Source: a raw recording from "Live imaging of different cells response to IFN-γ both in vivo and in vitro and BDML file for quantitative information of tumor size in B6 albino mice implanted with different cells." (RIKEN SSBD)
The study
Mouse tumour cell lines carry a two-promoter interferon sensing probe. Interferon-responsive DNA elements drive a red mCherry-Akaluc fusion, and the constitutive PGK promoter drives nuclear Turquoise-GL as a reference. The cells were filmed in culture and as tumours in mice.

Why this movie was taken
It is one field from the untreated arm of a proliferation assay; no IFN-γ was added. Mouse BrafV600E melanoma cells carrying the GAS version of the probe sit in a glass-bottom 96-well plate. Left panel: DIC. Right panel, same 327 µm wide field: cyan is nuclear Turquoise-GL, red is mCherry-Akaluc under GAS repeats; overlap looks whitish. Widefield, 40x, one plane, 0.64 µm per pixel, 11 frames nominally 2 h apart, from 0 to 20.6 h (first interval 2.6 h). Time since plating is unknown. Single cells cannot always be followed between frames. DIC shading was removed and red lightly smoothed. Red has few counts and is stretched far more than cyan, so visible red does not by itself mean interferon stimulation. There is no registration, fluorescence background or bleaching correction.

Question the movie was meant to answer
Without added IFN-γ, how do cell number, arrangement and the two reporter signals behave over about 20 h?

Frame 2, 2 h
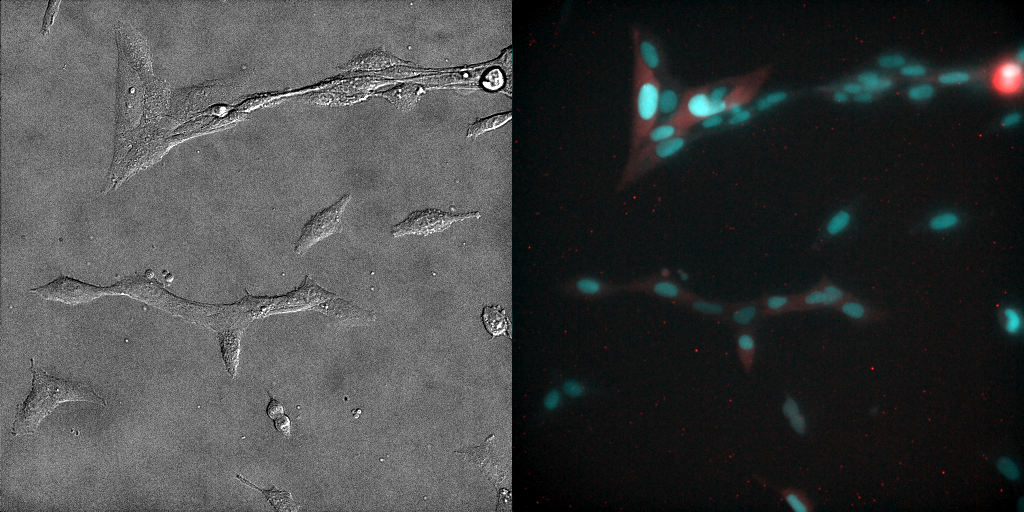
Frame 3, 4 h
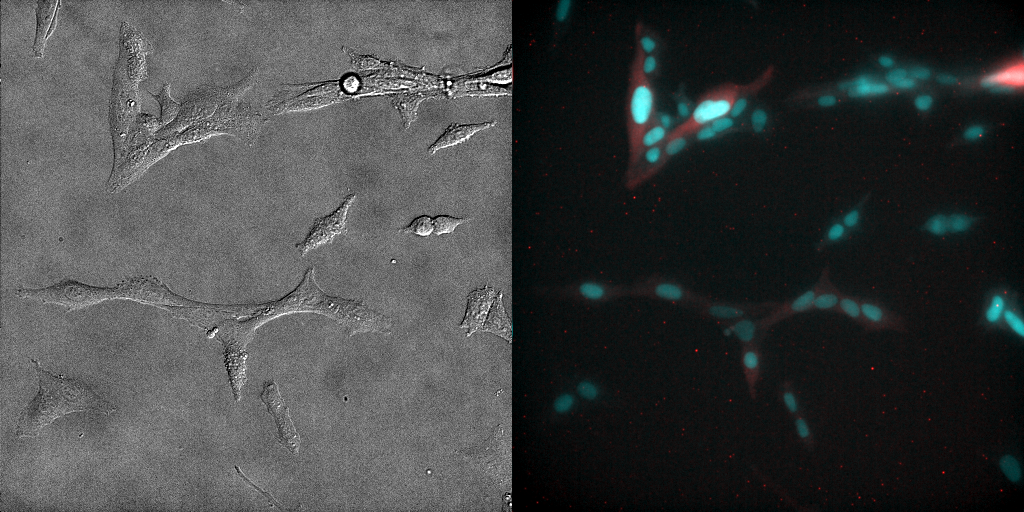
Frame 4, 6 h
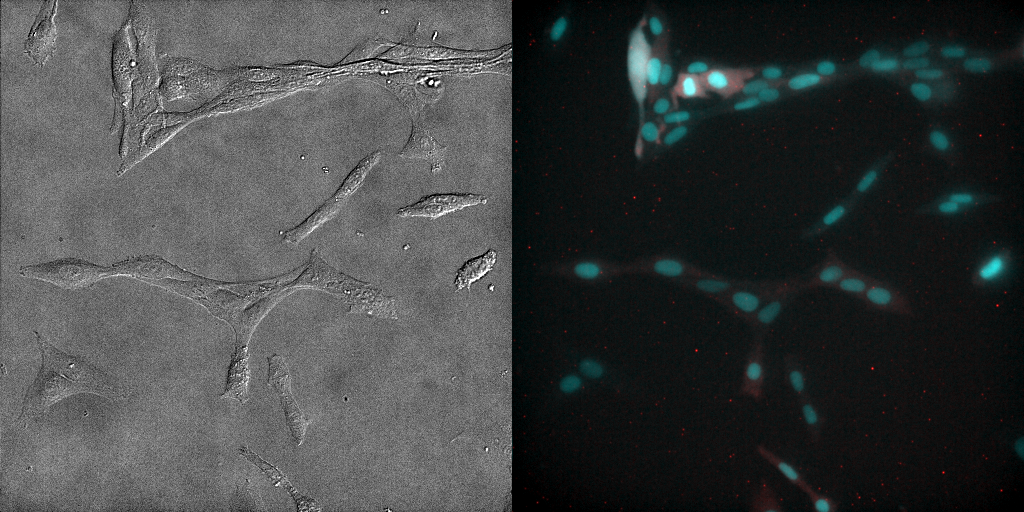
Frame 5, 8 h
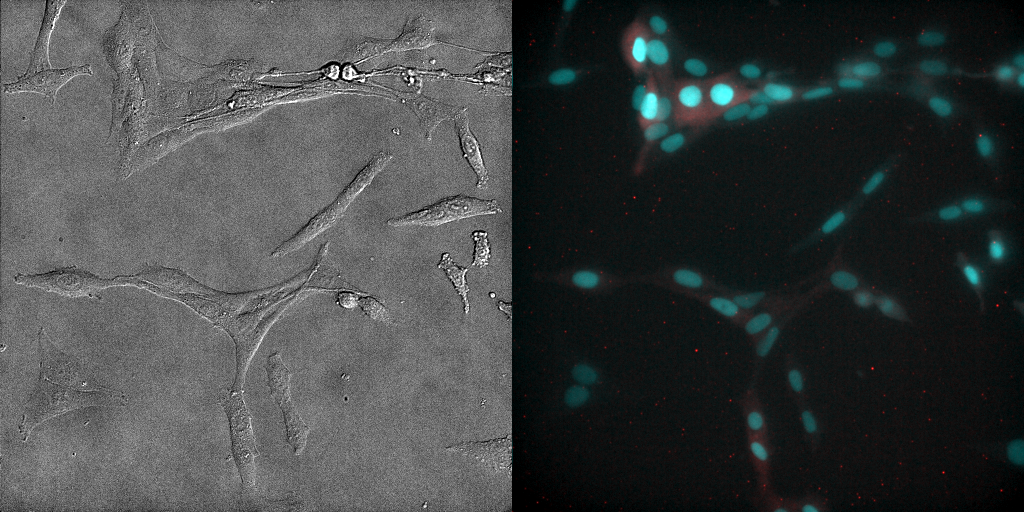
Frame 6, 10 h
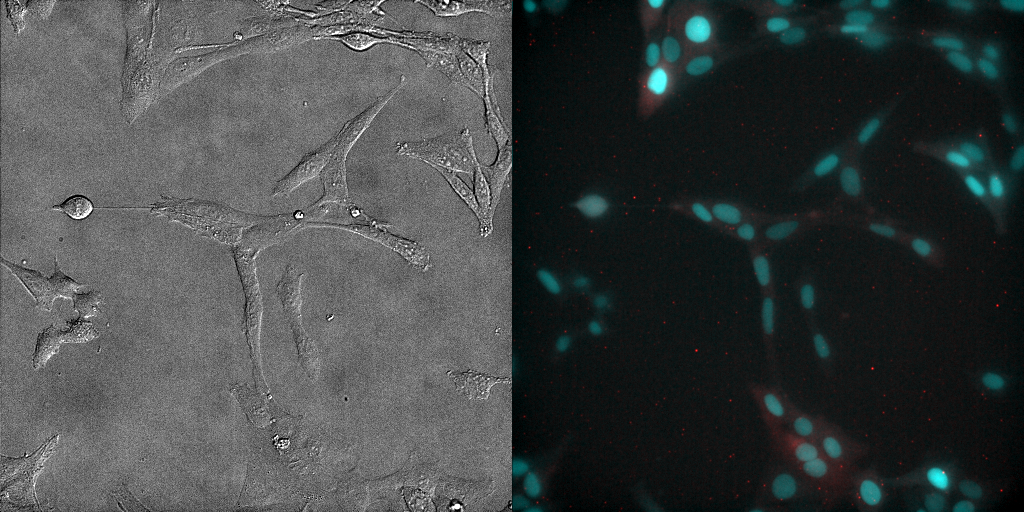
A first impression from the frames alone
One lineage spans a full cell cycle: both sisters divide in the same interval, about 14-16 h after their own birth. Seen: the two-lobed mitotic cell at 2 h becomes two compact nuclei at 4 h. This isolated pair can be matched by position through 16 h, and two nuclei become four by 19 h. Inference: taking the true first interval as 2.6 h, the sisters' cycle is roughly 14-16 h, and both finish it within the same sampling interval. A cell on the branch and another isolated cell divide in that interval too. A cycle this long predicts roughly 2.5-fold growth over 20.6 h, less than the fourfold rise in segmented nuclei. This supports inflation of the count by field shift and gives a local growth measure that does not depend on it. Sister cells often have similar cycle times in other cultures.

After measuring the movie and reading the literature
Two sister melanoma cells divide within two hours
In one filmed lineage, a melanoma cell divided about 2.6 hours into the film and both of its daughters divided again 14 to 16 hours later, between the same two pictures; one pair filmed every two hours cannot show that sisters are more alike than unrelated cells.

What the images cannot settle comes first. One sister pair sampled every two hours cannot show that sisters are more alike than strangers, and nothing here tests whether they share cytoplasm.

The lineage itself is well supported: one mother, two of two daughters. At 2.6 h an isolated spindle cell is caught in late division, with a deep furrow in DIC. Its daughters lie beside the downward branch and can be followed by eye in every frame to 16.6 h. The nuclear reporter climbs from about 27 and 24 units at 4.2 h to 60 and 50 at 16.6 h, and nuclear area doubles. At 18.6 h there are four small nuclei, with pair sums 64 and 55. A second segmentation confirms doubling and halving for the lower sister; it merges the upper sister's touching daughters, so that side rests on the first method and on the eye. The branch next door balances: five nuclei, one mitotic, become six. The cycle is therefore about 14-16 h.

The coincidence is weak evidence. Two independent cells of the same age would share this bin roughly 20-50% of the time. Larger studies do find sister correlations: 0.85 in leukaemia cells (PMC6303304) and 0.73 in colon cancer cells (PMC6299096). Four of five cells inspected divided in this interval, but they were hand-picked, one was already mitotic, and the field count rose as fast in three other intervals.

The sisters stay in one continuous outline with a faint neck, and long-lived bridges are known in mouse embryonic stem cells (PMC7594744). The furrow, the widening distance and the diverging reporter content favour two cells that merely touch.

The growth argument is only partly right. The cycle predicts 2.4- to 2.8-fold growth, and counts rise 4.2-fold here, 3.0 and 3.5 in sister wells. Following an approximate fixed patch through the plate shift does not remove the excess (5.1, 2.7 and 4.1-fold). Crawling in and undercounted early clumps remain untested suspects.

Other pairs do not replicate it. In s152 a red pair probably divided in neighbouring intervals. In this movie another pair divided together, but its birth is doubtful and would imply a far shorter cycle. In s153 a two-nucleus body became two mononucleate cells.

The probable source paper (PMC10511040) reports population counts and, in the passages read, no lineages. What is added is one ordinary cycle length from one pair.

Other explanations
1) Some of the four nuclei crawled in from the branch: about 7%. For: 2 h gap; upper pair touches the branch at frame 10; A's halving is not robust to segmentation. Against: branch count balances (5, one mitotic, to 6); four dim nuclei of similar content; pair midpoints fall within about 10 px of A and B.
2) A and B share cytoplasm or are one incompletely divided cell: about 10%. For: one continuous DIC outline and a faint cyan neck above background at every frame 3-9. Against: deep furrow at frame 2; separation grows from 29 to 66 px (59 at frame 9); masses diverge, A/B 1.09 to 1.20; red looks interrupted at frame 7.
3) Chance coincidence without any sister correlation: fully compatible with the lineage (0.2-0.5 by simulation).
4) Field-wide synchrony: about 10%. For: 4 of 5 inspected cells divided in frame 9->10, and the count rose 23%. Against: the count also rose 24%, 27% and 21% in frames 5->6, 7->8 and 8->9, so this interval does not stand out; the same interval gave 16% in s153 and 6% in s152. These rises include cells entering.
5) Focus or display artefact: below 2%. A, B and daughters are unsaturated in the segmentations, and camera specks stay put while cells move.

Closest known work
NEAREST: PMC6303304 (opened, passages): leukaemia cells in micro-trenches, cycle 19.7 ± 2.6 h, sister durations r = 0.85 against 0.25 for random pairs, mean difference 2.3 h, 85 pairs. Same phenomenon. Left as new: only one cycle length (14-16 h) for one pair of these BrafV600E cells.
PMC6299096 (opened, passages): colon cancer line, sister intermitotic correlation 0.73, 80 pairs.
PMC10511040 (opened): same cells and assay, population counts.
PMC7594744 (opened, passages): mouse ES sisters stay bridged (8.2 ± 3.8 h; HeLa 1.5 h) and exit pluripotency at correlated times; relevant to rival 2.
PMC9287415 (opened, passages): BRAFV600E causes cytokinesis failure and binucleate cells; relevant to nearby two-nucleus bodies.

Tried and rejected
Automatic linking failed its positive control. The shift script in a check crashed and was rerun.
Region-growing recheck merged A's touching daughters: B confirmed, A not confirmed by that method.
Left pair 'R' in this movie: one nucleus (54.1) at frame 1, two in one flat outline at frames 2-5 (28.7, 34.0 at frame 5), four at frame 6 (11.5, 11.9, 21.7, 19.9). Same-interval division, but birth is doubtful; read as sisters it would mean a 5.6-10.6 h cycle, against 14-16 h. A binucleate cell or overlapping nuclei at frame 1 is likelier. Not counted for or against.
s153 body: two nuclei in one outline, one furrow, two mononucleate cells; probably binucleate.
Registered window is approximate: late shifts mix plate and cell movement.
RAW DATA: gamma 0.8, 8-bit scaling and red smoothing could not create two nuclei becoming four; B's doubling and halving survive gamma 1.0-1.5. No time averaging is described. The 2 h sampling does make the coincidence coarse: the sisters may differ by almost 2 h, and identity between frames is inferred. Picking one clean lineage from a crowded field is a selection effect.

